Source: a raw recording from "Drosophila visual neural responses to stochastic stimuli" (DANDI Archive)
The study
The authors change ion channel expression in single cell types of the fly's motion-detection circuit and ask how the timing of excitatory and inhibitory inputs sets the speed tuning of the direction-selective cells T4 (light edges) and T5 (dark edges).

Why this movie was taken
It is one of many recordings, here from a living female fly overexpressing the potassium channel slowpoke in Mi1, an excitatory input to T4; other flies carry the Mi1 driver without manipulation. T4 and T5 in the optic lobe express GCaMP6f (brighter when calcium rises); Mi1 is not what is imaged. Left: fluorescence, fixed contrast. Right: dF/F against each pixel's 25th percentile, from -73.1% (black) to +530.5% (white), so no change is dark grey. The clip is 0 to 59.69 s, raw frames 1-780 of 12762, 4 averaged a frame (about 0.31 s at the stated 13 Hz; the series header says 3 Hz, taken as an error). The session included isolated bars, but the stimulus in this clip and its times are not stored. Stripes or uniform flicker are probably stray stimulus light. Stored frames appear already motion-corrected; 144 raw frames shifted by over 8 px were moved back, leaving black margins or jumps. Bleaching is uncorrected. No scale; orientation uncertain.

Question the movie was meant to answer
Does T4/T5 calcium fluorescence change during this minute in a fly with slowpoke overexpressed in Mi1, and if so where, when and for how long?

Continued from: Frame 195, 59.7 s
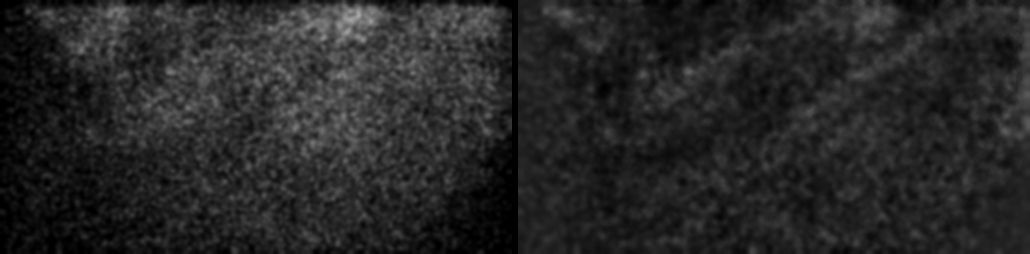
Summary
T4 and T5 neurons compute motion direction by comparing differently timed inputs from neighbouring columns. In the known circuit, Mi1 supplies fast excitation to T4 but not direct input to T5. Extra slowpoke in Mi1 would probably shorten that excitation. In this minute most T4/T5 neuropil stayed near its low-calcium baseline, with local, brief rises. A small group brightened at 7.7 s, and signal then travelled along the diagonal band at 8.9-10.2 s. A stronger sweep ran the same way at 12.0-12.9 s, accompanied by the parallel strip. One small site was raised almost continuously from 17.2 to 22.8 s. Several strips rose together at 25.2-25.8 s, and a compact group flickered at 28.0-29.8 s. Further probable rises came at 32.9-33.8, about 50.8-53 and 56.9-59.1 s, the last again advancing along the band. Between about 30 and 48 s the brain repeatedly moved, bringing a bright mass into view (31.4, 39.7, 46.5 s) that mimicked large calcium rises. The beaded rows at 36.0 and 41-43 s are similarly doubtful. By 59.7 s the band was again near baseline, probably partly through refocusing.

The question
Yes, in part. T4/T5 fluorescence changes, and some changes are probably calcium: compact sites and rows in the diagonal band and its parallel strip, lasting from under a second to about two seconds, and over five seconds at one site. The best evidence is at 8.9-10.2, 12.0-13.2, 17.2-22.8, 32.9-33.8 and 56.9-59.1 s. Onsets and ends are uncertain where focus changed. The large signals near 31.4, 39.7 and 46.5 s are mainly displacement. Bursts fall in similar windows (about 8-14, 24-26, 33-35, 46-48 and 57-59 s of the clip) across this and five other flies, three of them controls without extra slowpoke, more closely than chance would give. A shared visual stimulus therefore probably drives many of them, and their rough timing is not a mark of slowpoke. Without stimulus identity, matched imaging planes or separation of T4 from T5, nothing here shows what slowpoke in Mi1 does.

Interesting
1. Signal swept along the band in one direction at 9-10, 12-13 and 57-59 s, and perhaps the opposite way along the parallel strip at 33.5-34.2 s. Strips could be layers with different preferred directions, since T4/T5 subtypes for the four directions project to separate lobula plate layers (PMC6338461). Confidence is moderate for the sweeps, low for the reversal and the layers. Presenting edges in four directions while imaging T4 and T5 separately would test it.

2. Single sites outlasted the roughly one-second GCaMP6f decay (17.2-22.8, 56.9-59.1 s). The first falls where the other flies are quiet, which suggests ongoing spontaneous input to one column rather than common drive. Confidence is moderate to high that the signal persisted, low about its cause. Recording in darkness, with a calcium-insensitive red marker to correct for movement, and then blocking cholinergic input would help.

3. Brain displacement clustered between about 30 and 48 s. It may reflect bouts of struggling or walking, and locomotor activity is reported to alter fly motion vision (PMC3810598). Confidence is high for movement, low for behaviour. Filming the fly during imaging, and comparing T4/T5 responses inside and outside bouts, would test this.

